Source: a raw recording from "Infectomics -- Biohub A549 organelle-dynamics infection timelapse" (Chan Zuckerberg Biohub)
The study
The archive films live human A549 lung adenocarcinoma cells carrying fluorescent reporters, uninfected or infected with Zika or Dengue virus, in 3D on a combined label-free and light-sheet microscope, to follow organelles during infection.

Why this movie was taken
It is one of 16 fields of the Zika condition (MOI 5, well B2) for this marker; 4 uninfected fields (well A2) are the control. Nobody selected it for an event. Left: fluorescence, green = SEC61B (endoplasmic reticulum), magenta = pAL17 (viral infection reporter). The archive labels the plate's wells G3BP1; SEC61B is inferred from the plate name and signal pattern. From general knowledge, not the record, such sensors are ER-anchored and designed to move into the nucleus when the viral protease cuts them. Right: label-free phase, one plane, same field. 67 frames, 30 min apart, 3 to 36 h after infection (taking the archive's time as the first frame); 0.227 µm per pixel. Fluorescence is a projection that may miss part of the cells' depth, at gamma 0.7 with fixed contrast; the brightest parts can saturate. Bleaching, drift and focus are uncorrected. Fields of one well may overlap.

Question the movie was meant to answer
Do the reporter's location and brightness, the ER signal, and cell shape, number or survival change over the recording, and if so when and in which cells?

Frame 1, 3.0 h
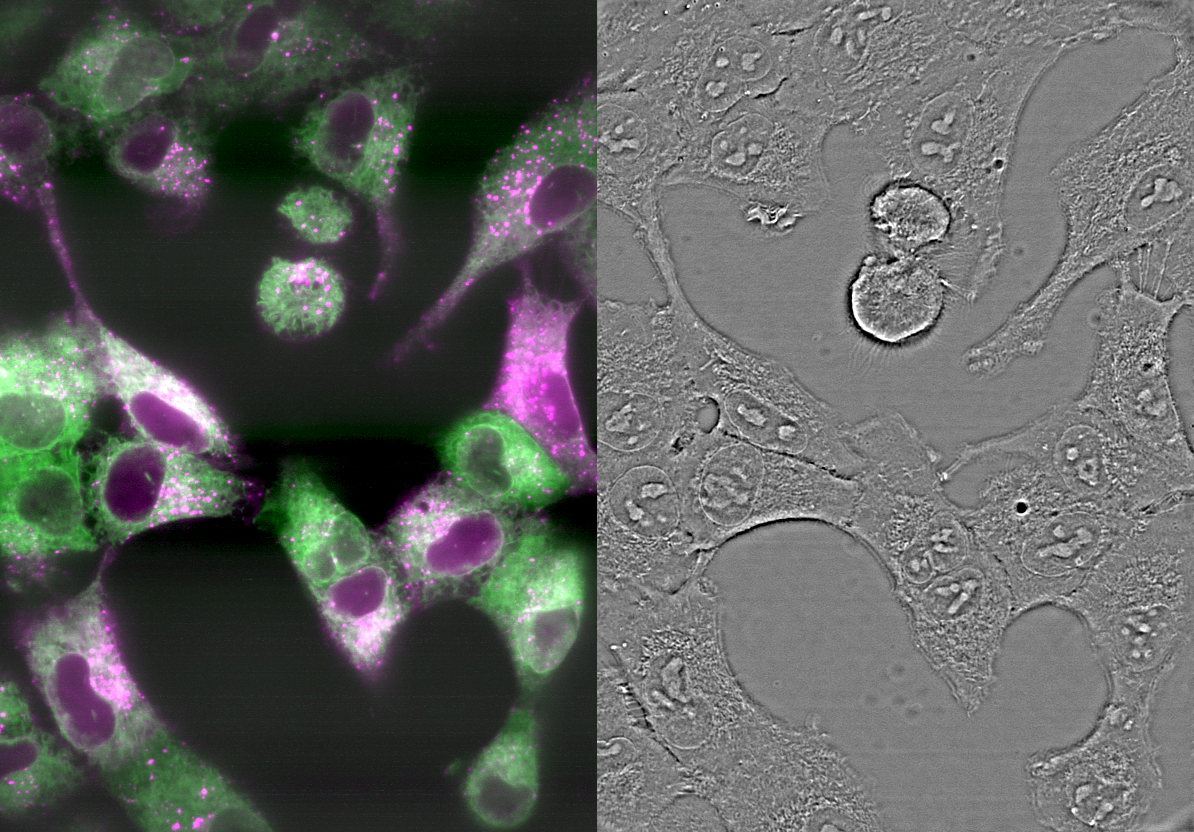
These A549 lung carcinoma cells carry SEC61B, a translocon subunit that marks the endoplasmic reticulum (ER) and the nuclear envelope continuous with it, and the pAL17 infection reporter. Zika virus is known to translate its RNA at the ER into one polyprotein, cut partly by the viral NS2B-NS3 protease, and to remodel ER membranes into replication sites. If pAL17 works like similar sensors, that protease would free it from the ER to enter the nucleus, so the movie tests when each cell makes this switch and what happens to its ER and survival.

At 3 h, most cells look healthy: they are spread, with nuclear rims, a reticular ER, prominent nucleoli and long protrusions into open space. Reporter levels differ widely between cells. pAL17 lies in the cytoplasm and in puncta, perhaps aggregates or lysosomes, yet many nuclei already hold a diffuse signal. Viral protease is probably scarce this early, so I take this as baseline leak or uncut reporter; infection would have to show as a rise within the same cell.

Two touching cells are rounded, with retraction fibres and no clear nuclear rim. They may be in or just leaving mitosis, though detachment or early death is possible.

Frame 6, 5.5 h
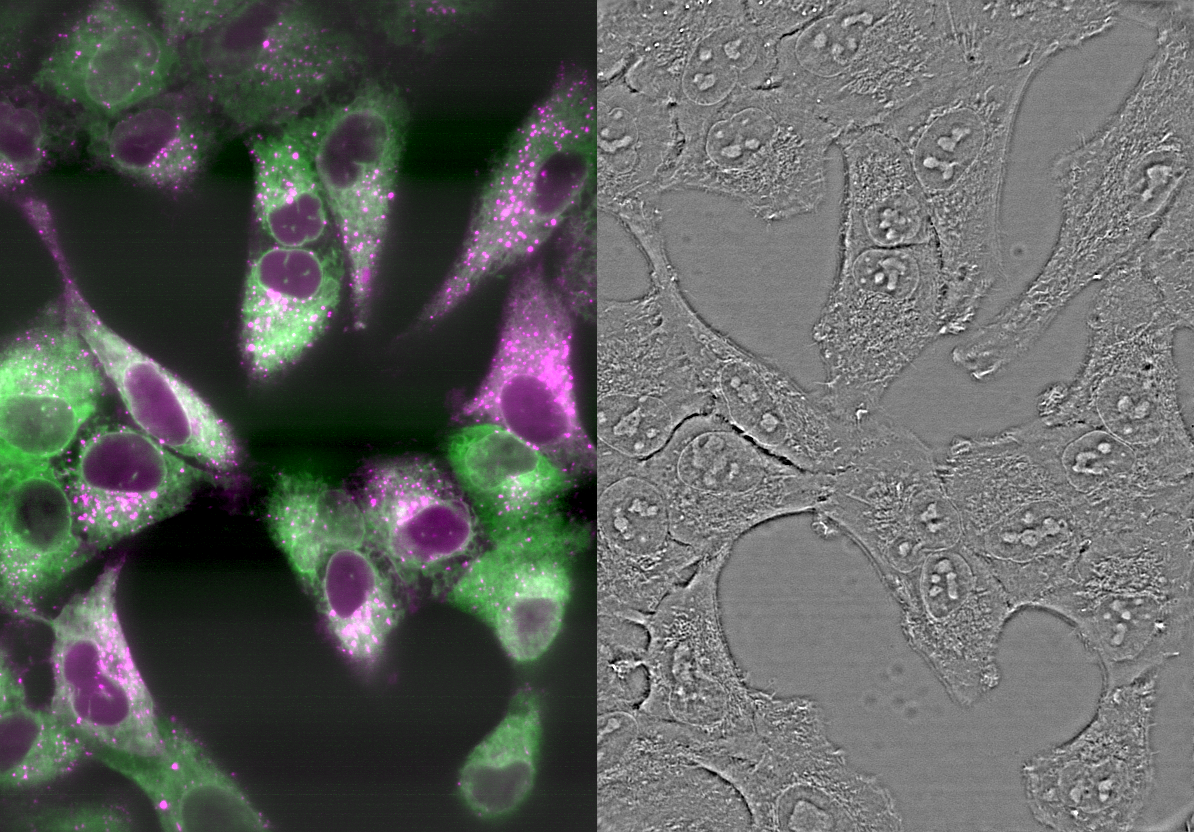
The two rounded cells were sister cells finishing mitosis, which settles the earlier doubt. By 3.5 h they have flattened and rebuilt nuclei; by 4 h SEC61B outlines both as ER membrane re-forms the envelopes. SEC61B-lined strands cross the young nuclei, probably envelope folds or trapped ER. Nucleoli, indistinct at first, are clear by 5.5 h, as expected when ribosomal RNA synthesis resumes. The sisters stay side by side, and pAL17 puncta cluster beside each nucleus before partly spreading out, perhaps lysosomes gathered near the centrosome.

pAL17 also fills both new nuclei within about 30 minutes of their appearance. A soluble pool was probably imported, or enclosed as the envelopes closed. This supports a baseline nuclear signal, though it cannot exclude some cleavage, so division can mimic an infection switch.

The other cells mostly shift shape and position, with no sustained nuclear rise, ER collapse or death. Infection therefore has no clear visible effect yet.

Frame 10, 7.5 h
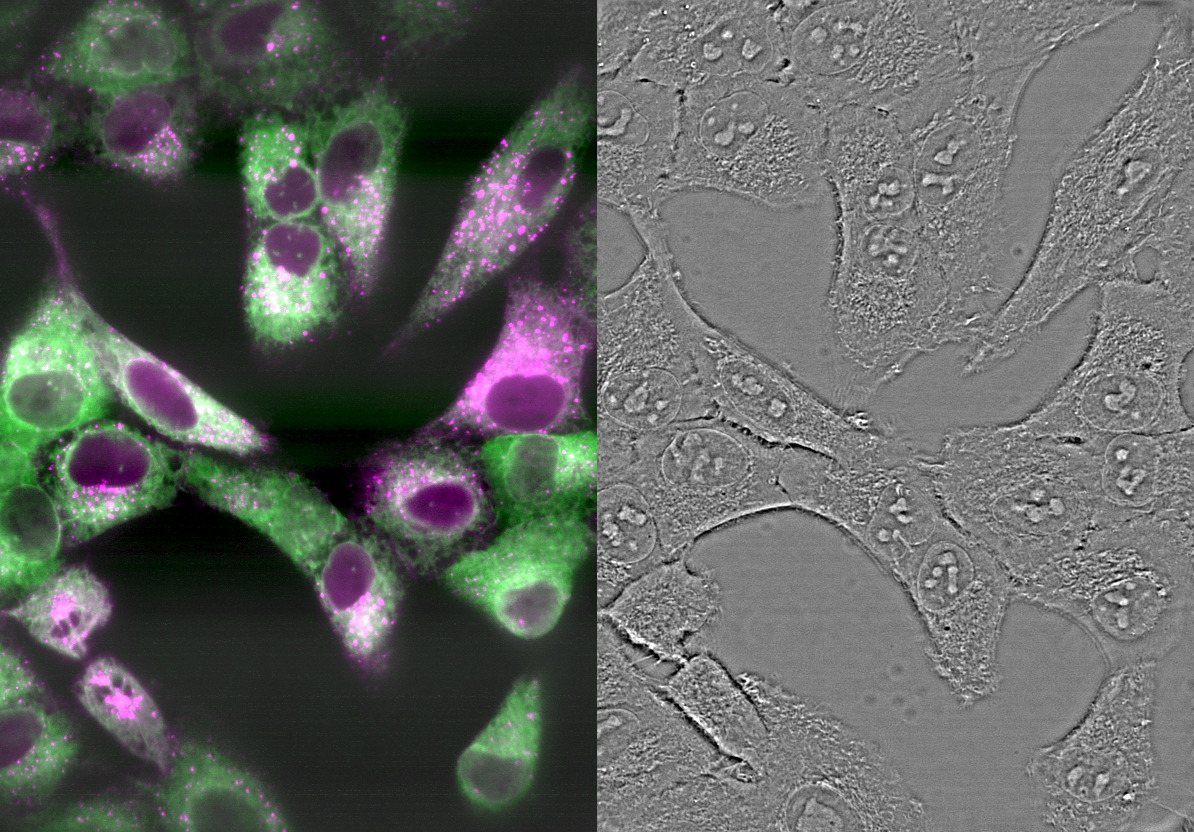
A second cell divides here, in the lower left group, which argues against a general early block to proliferation. At 6.0 h its lobed nucleus still holds pAL17, with strands crossing it, perhaps envelope folds deepening in prophase. By 6.5 h the rim and the filled nucleus are gone, so the envelope has opened and the soluble pool has mixed with cytoplasm. At 7.0 h the cell is round and an irregular central zone excludes both reporters, consistent with condensed chromosomes near metaphase. By 7.5 h two daughters have separated; pAL17 puncta cluster beside and between finger-like dark gaps, probably chromosomes, and no smooth nuclear rim has re-formed. Their fluorescence changes therefore report mitosis, not infection.

Between the central cells, a SEC61B-rich cell extends its ER-filled body along the gap toward its neighbour, probably by spreading or migration. The earlier sisters keep their nuclear signal, with fewer strands as their envelopes smooth. Elsewhere, no cell shows a sustained nuclear rise, ER collapse or death.

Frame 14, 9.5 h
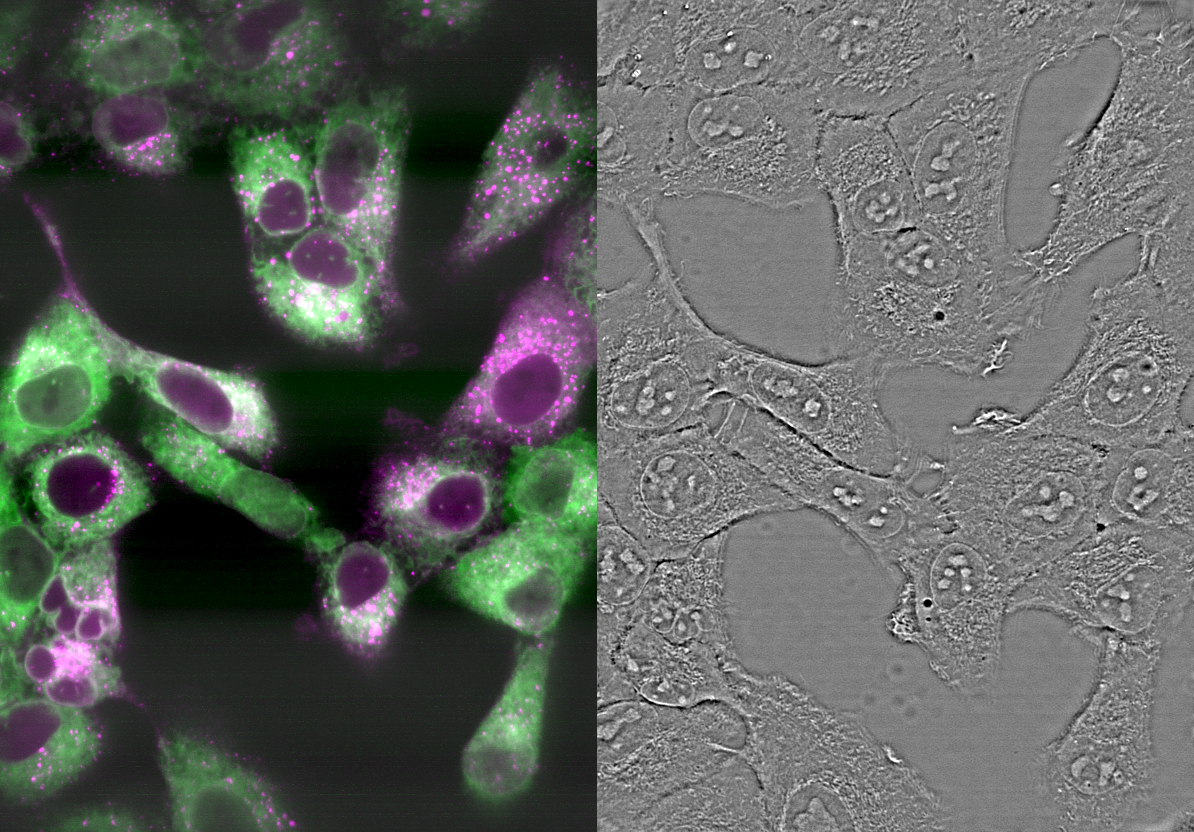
The two daughters of the second division have left mitosis, but each rebuilds its nucleus in pieces. By 8.0 h SEC61B-lined envelopes enclose pAL17-filled nuclei, already divided by membrane partitions, and by 8.5 to 9.5 h each daughter holds several rounded compartments. Unlike the first sisters' strands, these divisions do not smooth out. The gapped chromosome masses at 7.5 h suggest that ER invaded between poorly gathered chromosomes, or that some segregated badly, so the envelope sealed around separate groups. A projection cannot tell micronuclei from connected lobes. The mother's lobed nucleus at 6.0 h, which I read as prophase folding, may already have been abnormal. Zika is known to disturb mitosis in other cells, but aneuploid A549 cells also missegregate, so one case cannot assign the cause.

The daughters flatten against each other, and pAL17 puncta stay clustered between nuclear pieces. The brightest reporter cell, near the right-hand group, loses cytoplasmic signal without a nuclear gain, arguing against a cleavage switch; spreading or turnover is likelier. No cell dies.

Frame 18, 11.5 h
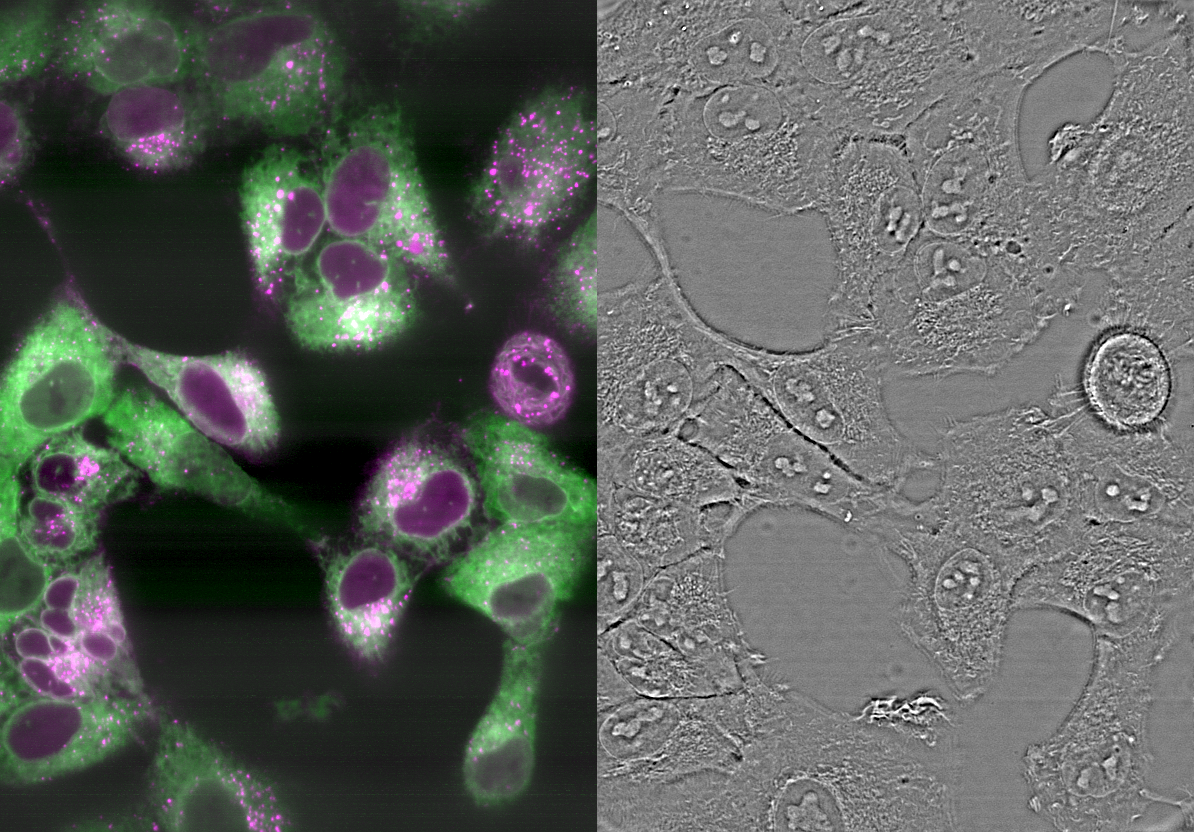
Two more cells enter mitosis, so infection still imposes no general division block. In the cell above the fragmented-nucleus daughters, pAL17 puncta indent the nucleus at 10.0 h, probably as centrosome-associated vesicles press on the envelope. By 10.5 h the cell has rounded and an irregular central zone excludes both reporters, as expected for condensed chromosomes. It has split by 11.0 h, and by 11.5 h each daughter holds a pAL17-filled, still uneven nucleus. The reporter-bright cell keeps its nucleus until 10.5 h, loses it while retracting by 11.0 h, and is round with a bar-like exclusion zone by 11.5 h, probably a metaphase plate. Its brighter body probably reflects the same reporter packed into a thicker cell.

The earlier daughters remain multilobed or micronucleated, so fragmentation outlasts mitotic exit. In the central trio, the largest nucleus fills more evenly with pAL17 without dividing. This could be cleavage, but incomplete depth coverage could produce it too. No cell dies.

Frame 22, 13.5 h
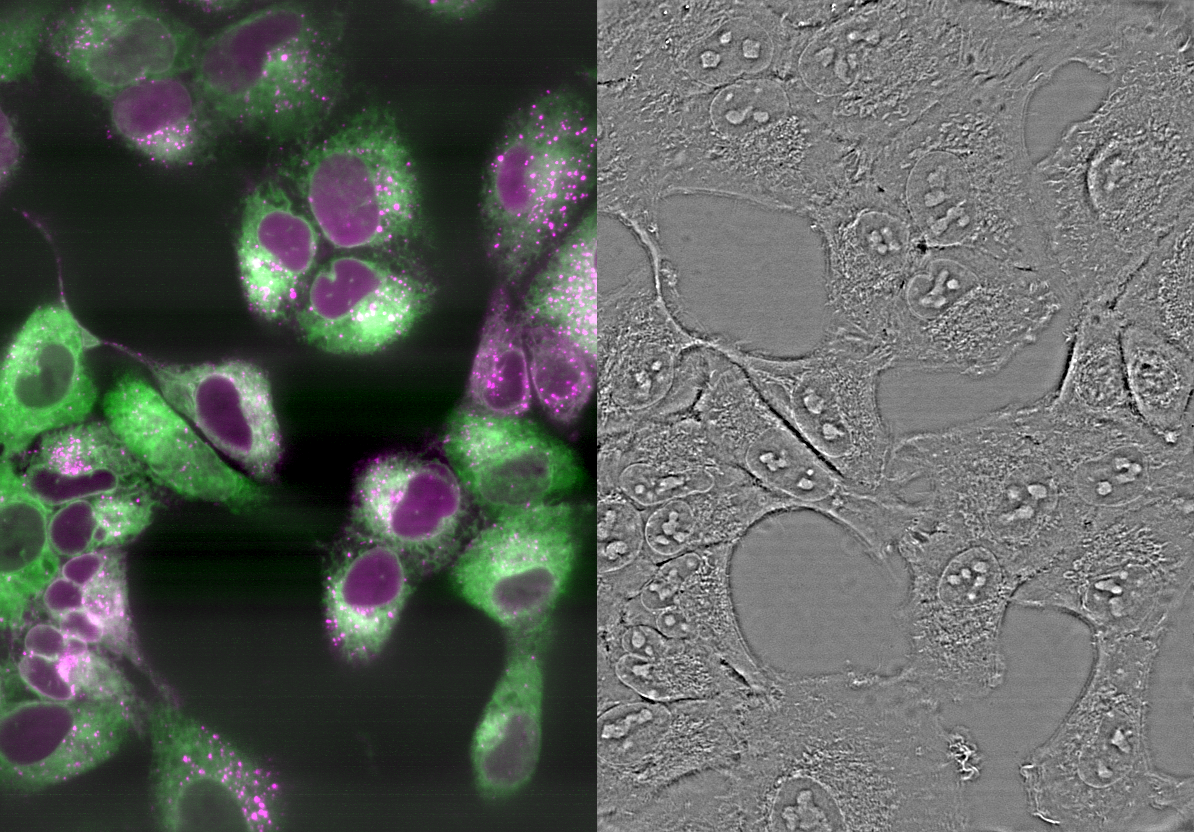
The reporter-bright cell completes mitosis. It stays round through 12.0 h, elongates by 12.5 h and is two rounded daughters by 13.0 h. By 13.5 h these have begun flattening, and pAL17 occupies their new nuclei, again linking nuclear signal to division.

The daughters born at about 11 h have less broken nuclei than the fragmented pair. A SEC61B-lined partition crosses one nucleus at 12.5 to 13.0 h, but by 13.5 h it appears as one curved nucleus, so the partition may be a deep envelope fold between connected lobes, although a projection could hide separate pieces. The older pair remains multilobed or micronucleated, so such severe fragmentation is not the rule here.

Reporter is now accumulating in nuclei that did not just divide. In the central trio, the largest nucleus holds about a third more pAL17 than at 11.5 h and about three times its 7.5 h level. Its two smaller neighbours, the sisters born at the start, hold steady until about 12.5 h and then begin to rise. Cleavage could do this, although shape or depth may contribute. Above the newest daughters, one undivided cell's nucleus also becomes more distinctly pAL17-positive by 13.0 to 13.5 h, but its changing profile makes it harder to read. No cell shows ER collapse or death.

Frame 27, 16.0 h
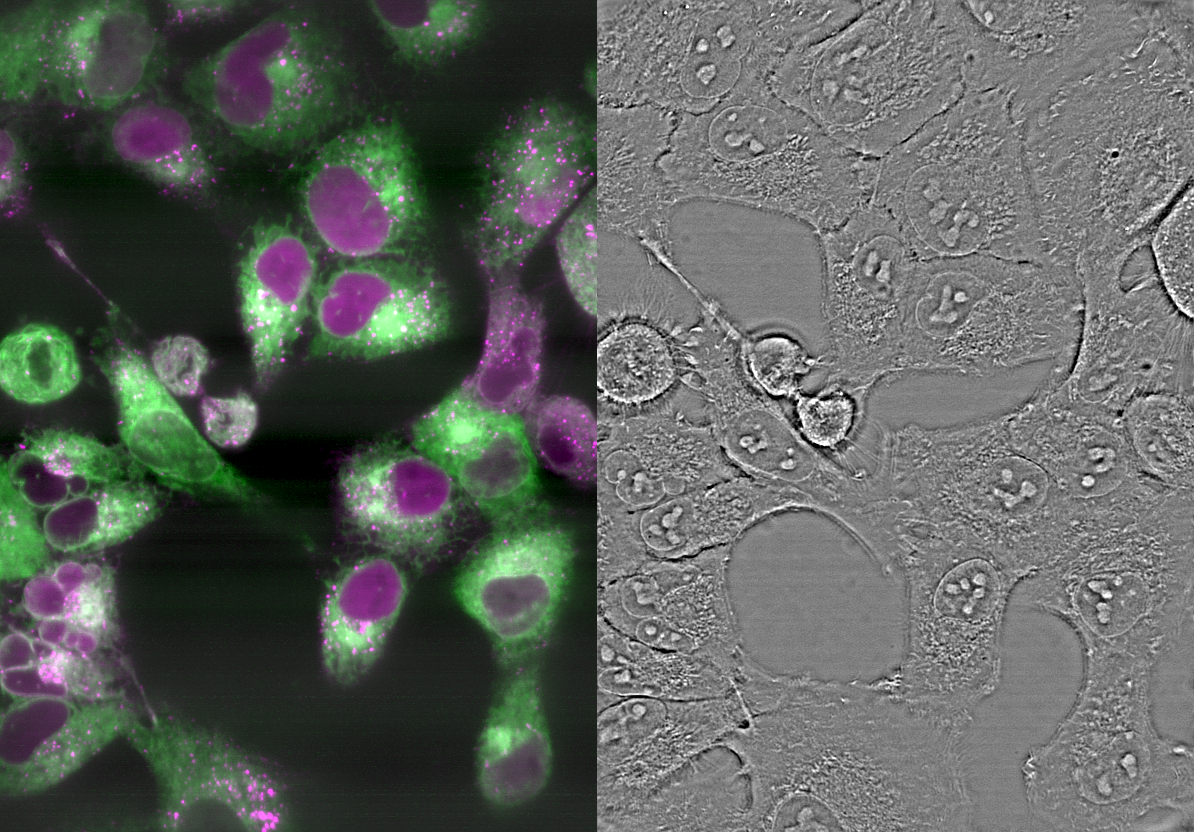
The first reporter rise shared by several undivided cells is under way. Between about 13 and 16 h, nuclear pAL17 climbs roughly 1.3- to 1.8-fold in all three trio cells and in the cell at the tip of the lower group, though none has just divided. Cleavage by viral protease would do this, and a shared rise in nuclei of different shapes makes thickness or depth a weaker explanation. In the lower trio cell and a pale-nucleus cell of the right-hand group, SEC61B also gathers into a dense patch beside the nucleus. The lower-right nuclei remain pale, so cells do not switch together.

Mitosis continues. The cell beside the long SEC61B-rich cell keeps a pAL17-filled nucleus until 14.5 h. By 15.0 h that filling is lost and a dark ring surrounds reporter-containing cytoplasm, probably condensed chromosomes around a forming spindle; it is two daughters by 16.0 h. The SEC61B-rich cell to its left rounds by 15.5 h, its ER in concentric layers outside a chromosome-like exclusion zone. A right-edge cell rounds by 16.0 h, fate unclear.

The upper daughter born at about 11 h now shows small rounded compartments beside its main nucleus. The candidate above the newest daughters cannot be judged, because reporter-rich cytoplasm overlies its nucleus. No cell visibly dies.

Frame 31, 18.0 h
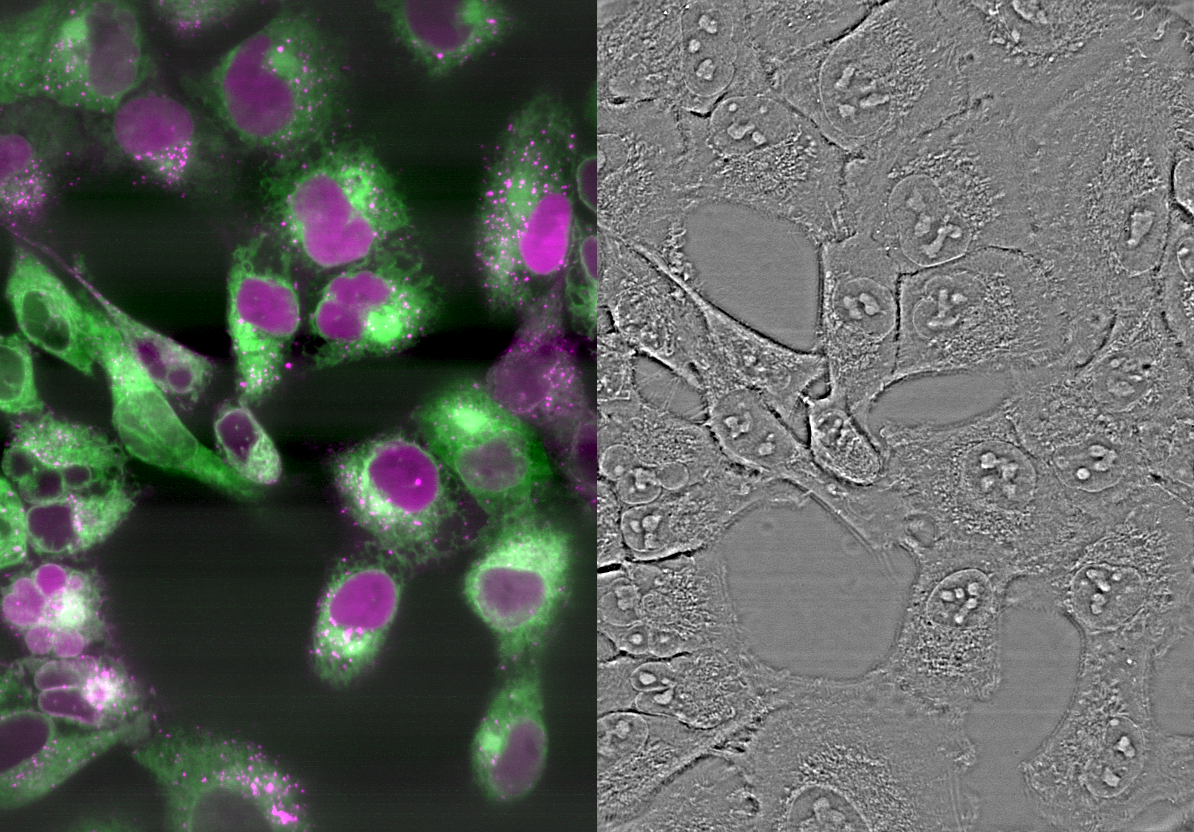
ER and nuclear changes suggestive of infection now appear together in the central trio, one large cell and the two sisters born at the start. The lower sister's nucleus goes from kidney-shaped at 16.0 h to distinctly lobed by 17.0 h, and the largest is notched by 17.5 to 18.0 h. In both, SEC61B gathers in a dense mass against the indentation. In Zika-infected HeLa cells, ER clusters form and converge beside the nucleus from about 16 h (PMC10754076), so this may be a replication compartment forming; centrosome-organised membrane is an alternative.

Nuclear pAL17 rises at the same time in many undivided cells. In the trio and the lower-tip cell it is now about twice its level at 12 to 13 h. The upper-right candidate, its nucleus no longer overlaid by cytoplasm, brightens steadily from 16.5 h while puncta remain. That cell also narrows, but the other nuclei do not all thicken, so cleavage explains the shared rise best. One fragmented-nucleus daughter brightens ahead of its sister, as if infection advances unevenly.

Mitosis still completes. The rounded SEC61B-rich cell splits by 17.0 h, and its upper daughter has a membrane-crossed, pAL17-poor nucleus by 18.0 h, so division need not yield a bright nucleus. The right-edge cell probably divided too. No cell visibly dies.

